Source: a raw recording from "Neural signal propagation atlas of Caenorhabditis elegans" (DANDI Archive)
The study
The authors stimulate single head neurons of C. elegans one at a time with a cell-sized two-photon spot, usually about every 30 s, while imaging calcium across the head. They ask how activity passes between neurons and how this compares with the anatomical wiring.

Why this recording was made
It is one of many made for the atlas, and was not chosen for what it shows. Worm 103 is an immobilized but awake young adult, wild-type background (AML462), with nuclear GCaMP6s (brighter = more calcium) and the light-activated actuator GUR-3/PRDX-2 in its neurons. Small spots are neuronal nuclei; much larger blobs are probably not neurons. Left: fluorescence. Right: dF/F against the first 7 s, orange up, blue down, saturating at ±100%, each frame averaged with the one before. Each frame is a maximum projection of about 25 planes, so depth is lost; 2 volumes/s, 119 frames, 0 to 59.01 s. Pulses: RIAL, 7.5–8.0 s; ADLL, 41.8–42.3 s. A ring marks the aim from 3 s before each pulse, red during it. Motion and bleaching are uncorrected; movement gives paired orange and blue edges, and a flash only during a pulse may be laser artefact. Scale not recorded; the view may be rotated or mirrored.

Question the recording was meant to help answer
Does calcium change in the targeted neuron or in others after each pulse, and if so where, when and in which direction?

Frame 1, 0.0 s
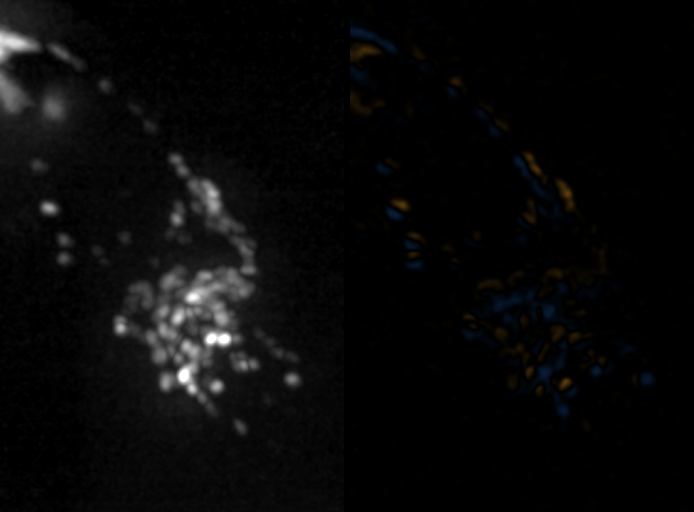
The system is the head nervous system of an awake, immobilized young adult worm. Its neurons' nuclei pack into ganglia around the nerve ring, the neuropil where they exchange chemical and electrical signals and release neuropeptides. The crowded group of nuclei is this ganglionic mass. The string of nuclei leaving it is probably the retrovesicular ganglion continuing into the ventral cord, which would put the body toward the large bright blobs, probably non-neuronal tissue. Because GCaMP6s sits in the nucleus, it reports a slowed, cell-wide version of calcium and misses local axonal signals.

The experiment will use GUR-3/PRDX-2 to excite two neurons in turn. RIAL is an interneuron known from other work to relay sensory information to head motor neurons, with calcium compartments in its axon that a nuclear sensor may not capture. ADLL is an amphid sensory neuron involved in avoidance and pheromone sensing.

No neuron has been stimulated yet. Nuclei differ widely in brightness, which mixes sensor expression with resting calcium and so does not rank activity. The paired brighter and dimmer edges on the outlying nuclei and the chain show tissue slightly displaced from its 7 s average position. In the crowded ganglia, the weak patchy changes are probably mostly the same displacement, though small spontaneous activity cannot be excluded.

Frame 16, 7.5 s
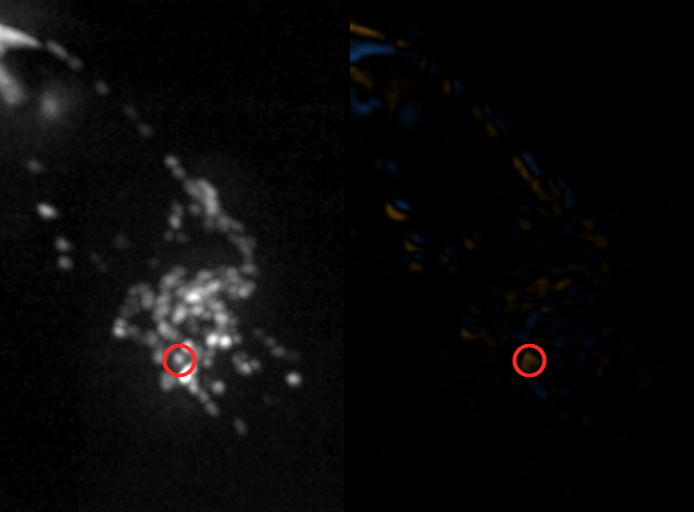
The RIAL pulse has just begun. GUR-3, a light-activated receptor working with the peroxiredoxin PRDX-2, should now be depolarizing the cell so that calcium enters. The targeted nucleus, flat against baseline at 5.0 and 6.0 s, brightens about 1.6-fold in raw fluorescence and fills the spot without a matching dark edge, so displacement alone explains it poorly. Still, laser light could produce the same flash: in another worm of this dataset a URXR pulse gives a flash that vanishes in the next volume, before a slow rise begins. Only a signal that outlasts the pulse will establish a RIAL response.

No other neuron can be called a follower. One central ganglionic nucleus, however, was already brightening before any light, from about 0.7 to 1.3 times its early mean between 0 and 7 s, so spontaneous activity is probably under way. The fainter patches across the ganglion accompany reversed paired edges on the outlying nuclei and the chain, already present by 5–6 s: the head has drifted through its average position to the other side, probably through slow residual movement of the awake worm.

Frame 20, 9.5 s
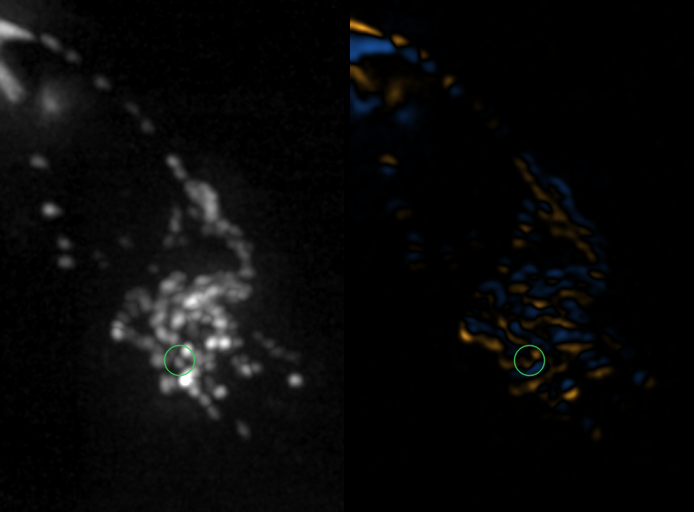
RIAL shows a flash with a short tail. Its nucleus reaches about twice baseline at 8.0 s, during the light, is still about 1.5-fold at 8.5 s and 1.3-fold at 9.0 s, and is back at baseline by 9.5 s even when followed as it moves. The peak is probably largely laser light, because the pulse flash in another worm of this dataset also dominates the nucleus and then vanishes. The tail outlasts the light, so a little early calcium entry through GUR-3-driven depolarization is possible, but so is an effect of the starting movement. So fast a fall would be unusual for calcium in a nucleus reported by GCaMP6s; a true response may still be to come.

The head itself deforms at 9.0–9.5 s: ganglion nuclei slide away from the body and toward the outlying side while the outlying nuclei move the other way, suggesting stretch rather than simple drift, probably from muscle contraction. One event cannot tie this to RIAL, despite its known connections to head motor neurons.

The central nucleus that was brightening before the pulse starts to dim at about 9 s. Its earlier rise marks it as spontaneously active, and the movement starts at the same time, so RIAL cannot be said to inhibit it. No follower is established.

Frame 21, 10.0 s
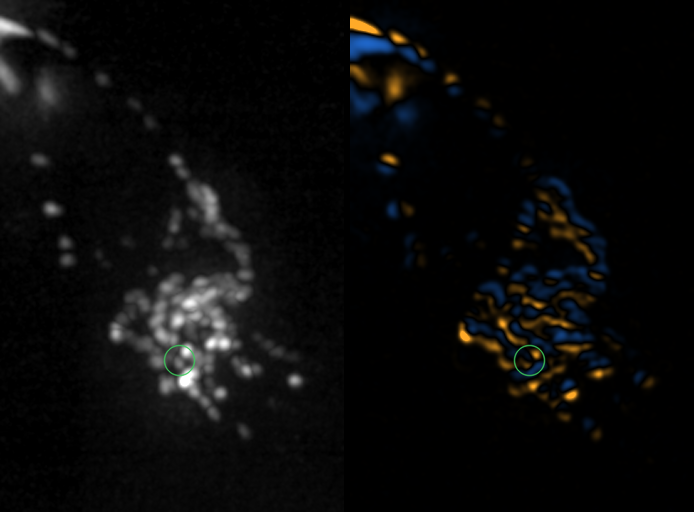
The worm is still deforming, but the movement now differs between regions. The ganglionic nuclei slow while they keep shifting toward the outlying side, whereas the far chain and the large body-side blobs swing quickly toward the body. The near chain nuclei shift mainly sideways to the chain's axis, and the outlying nuclei shift toward the chain's side, several of their paired edges turning from lengthwise to crosswise. This adds a sideways bend to the stretch suggested earlier, probably from body-wall muscle contraction in the awake worm. Its cause, including any contribution from RIAL, remains unknown.

The stronger contrast across the ganglia is not spreading excitation: most brightening still lies beside dimming in the same pattern. The targeted RIAL nucleus, followed to its new position, sits close to its baseline brightness, so its first signal has ended and no second rise has begun. No follower or inhibited neuron can be identified.

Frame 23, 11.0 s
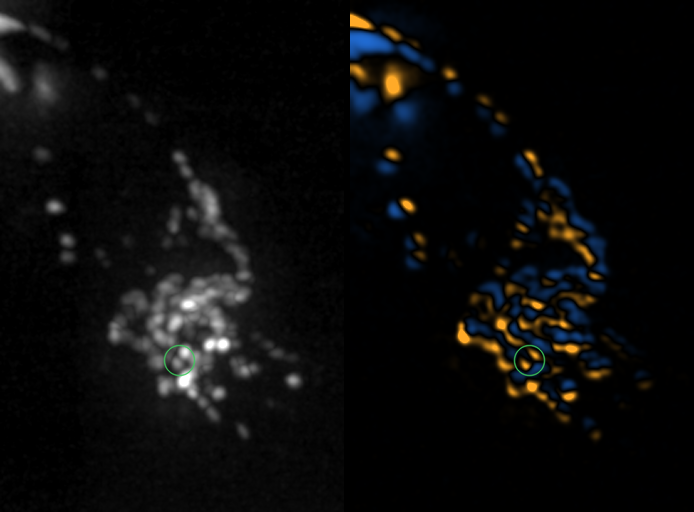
The worm's tissue is still stretching, now mainly on the body side of the ganglia. The far chain nuclei and the large blobs keep moving bodyward, the outlying nuclei move toward the chain's side, and the ganglionic mass shifts only slightly farther toward the outlying side. This graded displacement fits continued strain from body-wall muscle better than a rigid slide of the worm. At the opposite end, the isolated nucleus loses much of its edge contrast as it returns toward its baseline position, so the head is also still bending slightly.

RIAL is no longer quite at rest. Its nucleus, followed as it moves, is about 1.25 times baseline at 10.5–11.0 s. That is only just beyond its volume-to-volume flicker of about 13%, but a slow calcium rise starting 2–3 s after the light would look like this. The bright pair near RIAL gains contrast at its edges only: its own brightness does not change beyond flicker, although it is near the display ceiling, so a small rise could be hidden. No follower or inhibition is established.

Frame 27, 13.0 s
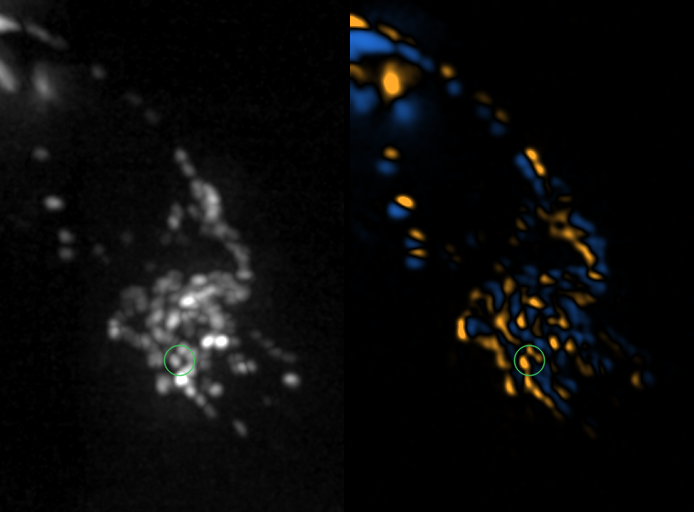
RIAL now shows a delayed rise. Its nucleus, followed as the tissue moves, climbs to about 1.4–1.7 times baseline by 12–13 s, 4–5 s after the light. This slow build-up is what nuclear GCaMP6s should report after GUR-3-driven depolarization, and a URXR pulse in another worm of this dataset gives the same sequence of flash, reset and slow rise. Overlap with a neighbour in the deformed head remains a rival, but the signal stays with the nucleus and fills it.

The head is recoiling meanwhile: the ganglionic nuclei, displaced away from the body since 9.0–9.5 s, move back toward it, fastest around 11.5–12.0 s. The outlying nuclei travel bodyward by a similar amount while the most body-side blobs shift less, so the stretch between ganglia and body is easing, probably as body-wall muscle relaxes and the elastic tissue returns.

The nucleus on the ganglion's chain-facing side has begun to brighten, by about a quarter over the last 3 s. It is the first follower candidate for RIAL, but one rise cannot be told from spontaneous activity. The central nucleus that ramped up before the pulse has fallen to about 0.7 of its early mean; its independent rise keeps this from counting as inhibition.

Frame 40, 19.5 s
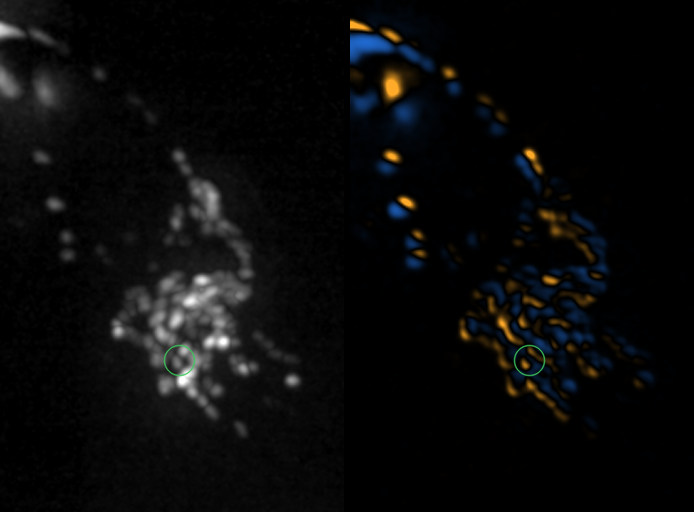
RIAL's calcium signal runs its course while the worm holds still. From 13 to about 17.5 s the head barely moves, yet the RIAL nucleus stays about 40% above baseline, peaks near 14–14.5 s, and returns to baseline by 19–19.5 s. A rise and fall within one held posture is hard to explain by displacement, so a slow RIAL response is probable.

Two other nuclei gain signal over the same seconds. The nucleus on the ganglion's chain-facing side, rising since about 10–11 s, flickers strongly but reaches about 1.6 times baseline by 18 s. A nucleus beside the near chain starts later, around 13–15 s, and reaches about 1.4-fold by 18 s. Both follow RIAL, but so slowly, and after a single pulse, that spontaneous activity explains them as well. The central nucleus that was active before the pulse stays low. The bright pair near RIAL mainly flickers from volume to volume, with one member slightly dimmer; inhibition is not established.

The ganglionic nuclei then ease back toward their baseline positions by 18.5–19.5 s, and the outlying nuclei and the large body-side blobs shift slightly away from the body. Steady muscle tone followed by slow relaxation probably explains this, with elastic tissue contributing.

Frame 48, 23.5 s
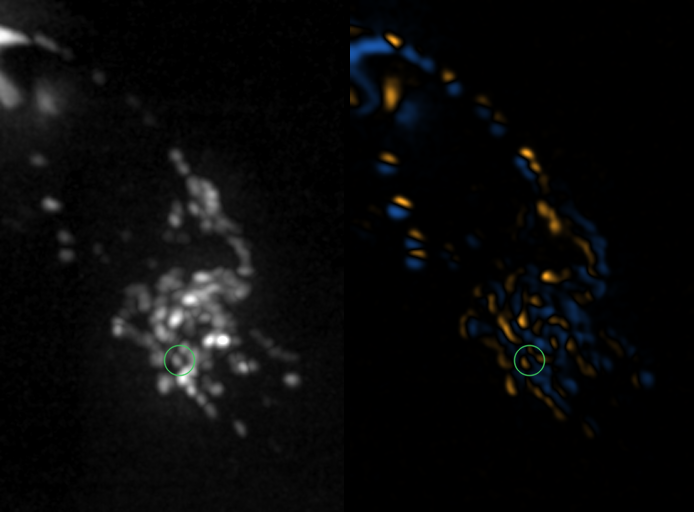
RIAL is back near baseline and stays there, which closes its transient. Its likely companions do not follow it down: the nucleus on the ganglion's chain-facing side holds about 1.5–1.7 times baseline, and the nucleus beside the near chain grows to about 1.9-fold by 23 s, becoming more compact. Their signals stay with the nuclei as the posture changes, so rising calcium is more likely than overlap. They rise together, slowly and well beyond RIAL's own response, which suggests a shared spontaneous state at least as much as transmission from RIAL. The bright pair near RIAL flickers between volumes without a lasting change beyond a slight dimming of one member.

The worm continues to unbend: the outlying nuclei and the nearest chain nuclei move sideways toward their baseline positions, and the large body-side blobs edge toward the ganglia. The ganglionic nuclei move less, with a slight bodyward shift by 23 s. Body-wall muscle is probably still relaxing, with a small new adjustment at the end. No follower is established.

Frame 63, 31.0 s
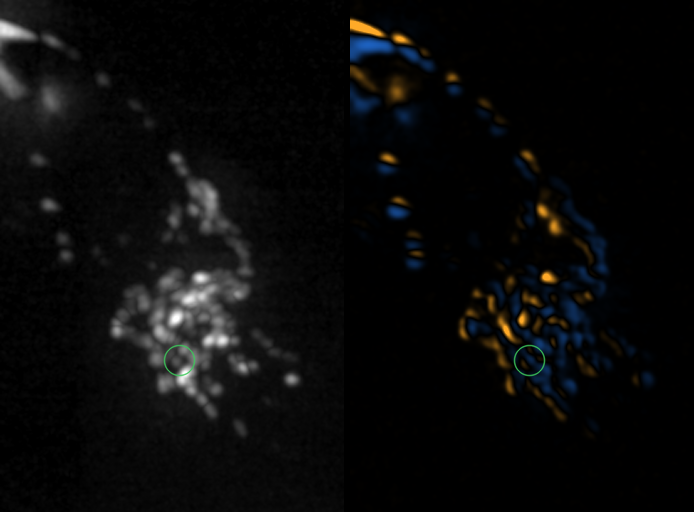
Two slowly active neurons now stand out because the ganglia are nearly still from 25 to 30 s. The nucleus on the ganglion's chain-facing side and the one beside the near chain both reach about twice baseline, filled and compact, without an equally strong dark edge. Their climb has been gradual and joint since shortly after the RIAL pulse, so a sustained calcium rise is likely. Its slow course, long outlasting RIAL's response, still fits a spontaneous state as well as anything RIAL started. A central ganglionic nucleus also drifts up to about 1.3 times baseline, while the one that ramped before the pulse stays near half its early mean.

RIAL shows no renewed rise and sinks below its starting brightness. The bright pair near it flickers from one volume to the next, which accounts for its apparent dimming at 31.0 s, so inhibition remains unestablished. The nearby chain and body-side blobs settle slowly, probably because body-wall muscle tone is steady.

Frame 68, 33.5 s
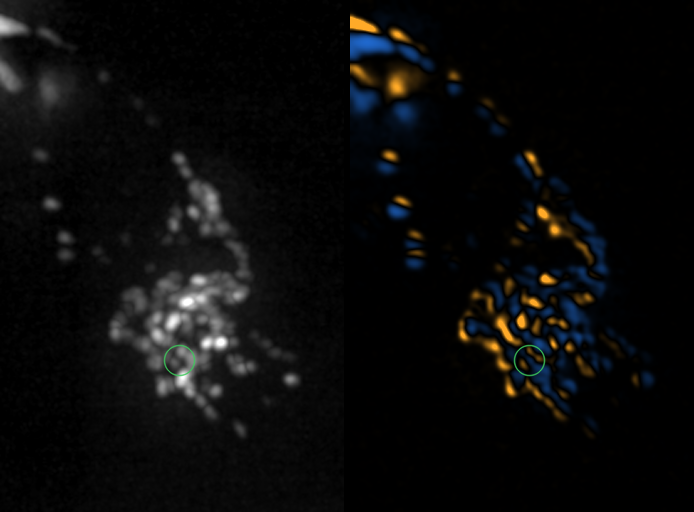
The worm stretches again: from about 31.5 s, and faster by 33.5 s, the ganglionic nuclei shift toward the outlying side and slightly away from the body while the outlying nuclei move toward the chain's side and the body-side blobs swing bodyward. The deformation resembles the one that began at 9.0–9.5 s, so it is probably another change in body-wall muscle tone. No pulse has occurred for 25 s, so the awake worm can make such movements without a recent stimulus, which weakens any link between the earlier stretch and RIAL.

The nucleus on the ganglion's chain-facing side and the one beside the near chain stay near twice their baseline as the tissue moves. The smaller signal of the first at 33.5 s is within its usual volume-to-volume flicker, so sustained calcium remains the better reading. Contrast on the bright pair near RIAL and at other ganglionic edges grows with the shift and reports movement. RIAL itself is dim, about a third below its starting brightness, although it lies in a posture not unlike that of its earlier rise. No follower or inhibited neuron is established.

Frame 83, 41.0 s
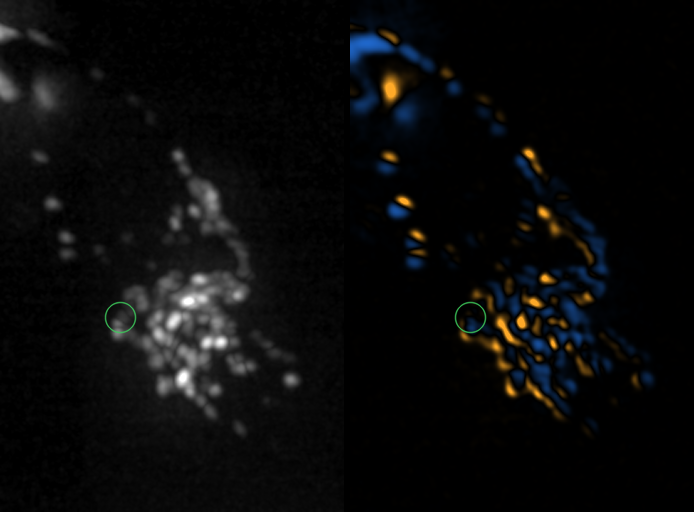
The worm's stretch peaks around 35–36 s, as large as the one after the RIAL pulse, and then eases slowly, probably as body-wall muscle tone falls again. The ganglionic nuclei are still displaced at 41.0 s while their edges weaken, and the body-side blobs and the far end of the chain continue to shift back.

The nucleus on the ganglion's chain-facing side stays near twice its baseline through the whole movement, so depth or overlap explains it poorly and sustained calcium is likely. The central nucleus that was active before the RIAL pulse brightens again, from about half to 0.9 of its early mean by 38–40 s. With no recent stimulus, this second ramp again points to spontaneous activity. RIAL remains dim in the displaced head, so posture alone does not reproduce its earlier rise.

The aim is now on ADLL, at the ganglion's outlying margin, but no light has reached it. Its nucleus is dim in raw fluorescence and displaced away from the body, with a bright neighbour touching it, so ADLL starts from a motion-biased baseline. A real response should fill the nucleus itself, travel with it and outlast the pulse.

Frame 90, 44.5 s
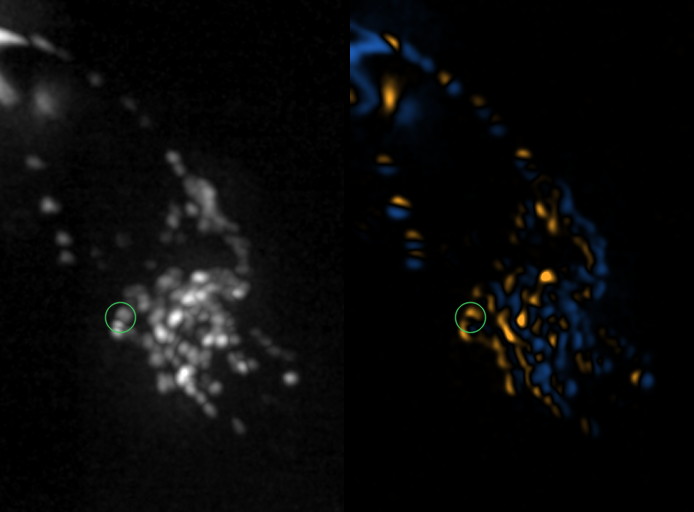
ADLL probably responds. Its aim shows no flash at 42.0 s and its nucleus stays dim through 44.0 s, apart from a weak partial brightening at 43.0–43.5 s. At 44.5 s, just over 2 s after the light ended, the nucleus becomes two to three times brighter in raw fluorescence and fills as a round spot. A rise after the light argues against laser artefact. The step is abrupt and coincides with a small shift of the outlying side, probably as body-wall muscle relaxes, so movement or sampling in depth may have sharpened it. But the nucleus that lights up is the dim one inside the aim, not its bright neighbour moving in.

The neighbour brightens too, from 42.5 s. In the outlying half of the ganglion, a small nucleus that had been drifting up before the pulse rises faster, to about 1.5–1.6 times its starting level, and a larger one steps from about 1.2 to 1.5. Both are follower candidates for ADLL, although the first began early and the second steps in the same volume as ADLL itself. The nucleus on the ganglion's chain-facing side was already near twice baseline and only flickers, so it no longer qualifies as a follower.

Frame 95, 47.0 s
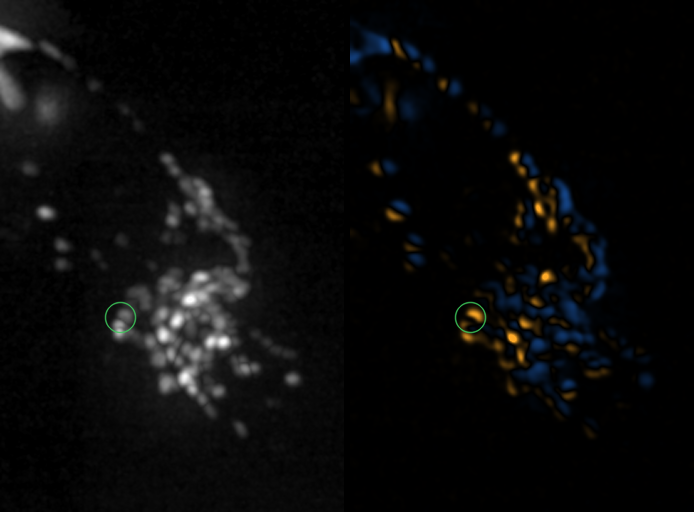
ADLL's response is now clear enough to call probable with some confidence. Its nucleus stays two to almost four times brighter than before the pulse, with a first maximum around 45.5–46.0 s, about 3–4 s after the light ended, and a dip by 47.0 s. In raw fluorescence it is a filled round spot beside its neighbour; the half-moon of brightening comes from comparing it with a displaced baseline. Paired edges along the ganglion's outlying side fade meanwhile, so shared displacement cannot supply the rise. This fits slow nuclear calcium after GUR-3-driven depolarization.

The head is also shortening: the outlying nuclei and body-side blobs move toward the ganglia, with several outlying nuclei passing their baseline positions near 46 s. Changing body-wall muscle tone probably drives this; one event cannot assign it to ADLL.

Two nuclei in the outlying half of the ganglion condense from edges into compact bright spots as the movement fades: the larger holds about 1.5 times its starting brightness and the smaller climbs to about 1.9. They are the best follower candidates for ADLL, but single rises, one of them begun before the pulse, do not establish it. The chain-facing nucleus stays high, with no change locked to ADLL.

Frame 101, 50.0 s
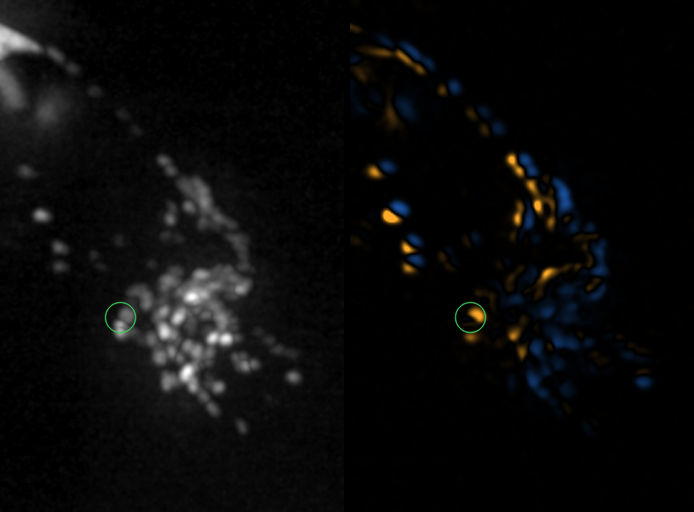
ADLL's calcium signal persists while the head passes close to its starting posture, which gives the cleanest view so far. Around 48.5–49.0 s most paired edges in the outlying half of the ganglion have faded, yet the ADLL nucleus is more than three times as bright as before its pulse, and it remains more than twice as bright at 50.0 s. It was dim in a similar posture before 8 s, so displacement cannot explain the signal. The dip at 47.0 s and the second maximum may be two phases of the response or sampling flicker.

The larger nucleus in the outlying half of the ganglion stays about 1.5–1.6 times its starting brightness and the smaller one about 1.8-fold, so both remain follower candidates for ADLL. Their loss of contrast after 48.5 s is partly flicker. The nucleus on the chain-facing side stretches into a streak in the difference signal but keeps about 1.6 times its baseline.

The head finishes shortening: body-side blobs and far chain nuclei settle near their starting distance, while the outlying and near chain nuclei slide toward the outlying side, probably through changing body-wall muscle tone. Several nuclei on the far side of the ganglion are dimmer than at the start, including the spontaneously active central one. Bleaching, depth or falling calcium could cause this, and much of the decline began long before ADLL's pulse, so it is not inhibition by ADLL.

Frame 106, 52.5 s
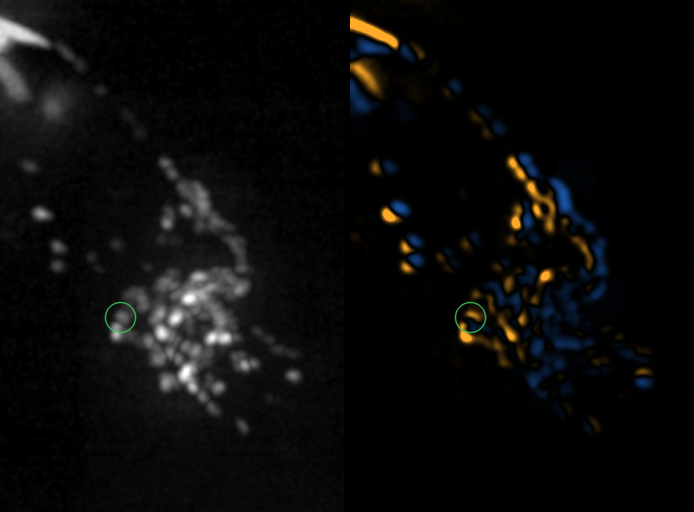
ADLL's response is declining gradually. Its nucleus falls from its second maximum to about 2.4 times the pre-pulse level by 52.0–52.5 s, and stays visible as a round spot in raw fluorescence. The arc and the new dark patch at the aim arise because the tissue is sliding again and the baseline no longer lines up; the nucleus inside is still bright. A slow fall of nuclear calcium therefore explains the weakening better than displacement alone.

The worm's head is deforming differently at its two ends, probably through uneven body-wall muscle tone. The large body-side blobs and far chain nuclei shift, fastest around 51–51.5 s, while nuclei in the outlying half of the ganglion move farther toward that side. The middle outlying nuclei barely move.

Of the two follower candidates in the outlying half of the ganglion, the smaller fades to about 1.5–1.6 times its starting brightness, roughly alongside ADLL, and the larger holds at about 1.5. The nucleus on the chain-facing side condenses from a streak to a spot by 51.0 s without a real change in level. The diffuse dimming partly breaks into paired edges, which further weakens inhibition as its cause.

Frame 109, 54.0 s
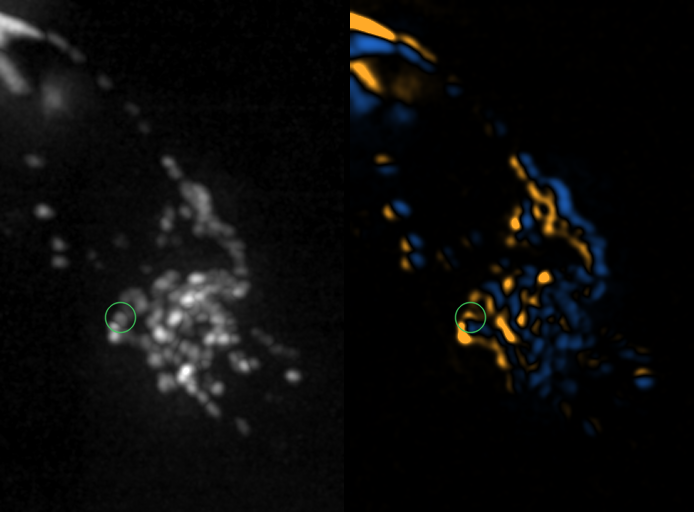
ADLL remains well above its pre-pulse level, at about 2.4-fold through 54.0 s, with no renewed rise. The arc at its aim fades because the nucleus slides toward the outlying side and its baseline is misaligned; in raw fluorescence the nucleus itself is still a visible spot, so its calcium is probably still elevated about 12 s after the pulse.

The worm's head is lengthening again on its body side, reversing the shortening seen until about 50 s. Mostly after 53.0 s, the large blobs move away from the ganglia, the far chain nuclei swing bodyward and outward from the chain, and the outlying nuclei shift more weakly bodyward and toward the chain. The ganglia shift several times less than the blobs, mainly toward the outlying side, so the strain is again graded rather than a rigid slide, probably reflecting changing body-wall muscle tone.

The nucleus on the chain-facing side stays about 1.7 times its baseline, as it has since long before the pulse, so sustained calcium is plausible but unrelated in time to ADLL. The smaller follower candidate keeps falling, to about 1.3 by 54.0 s, while the larger stays near 1.5. Patchy dimming elsewhere persists without establishing inhibition.

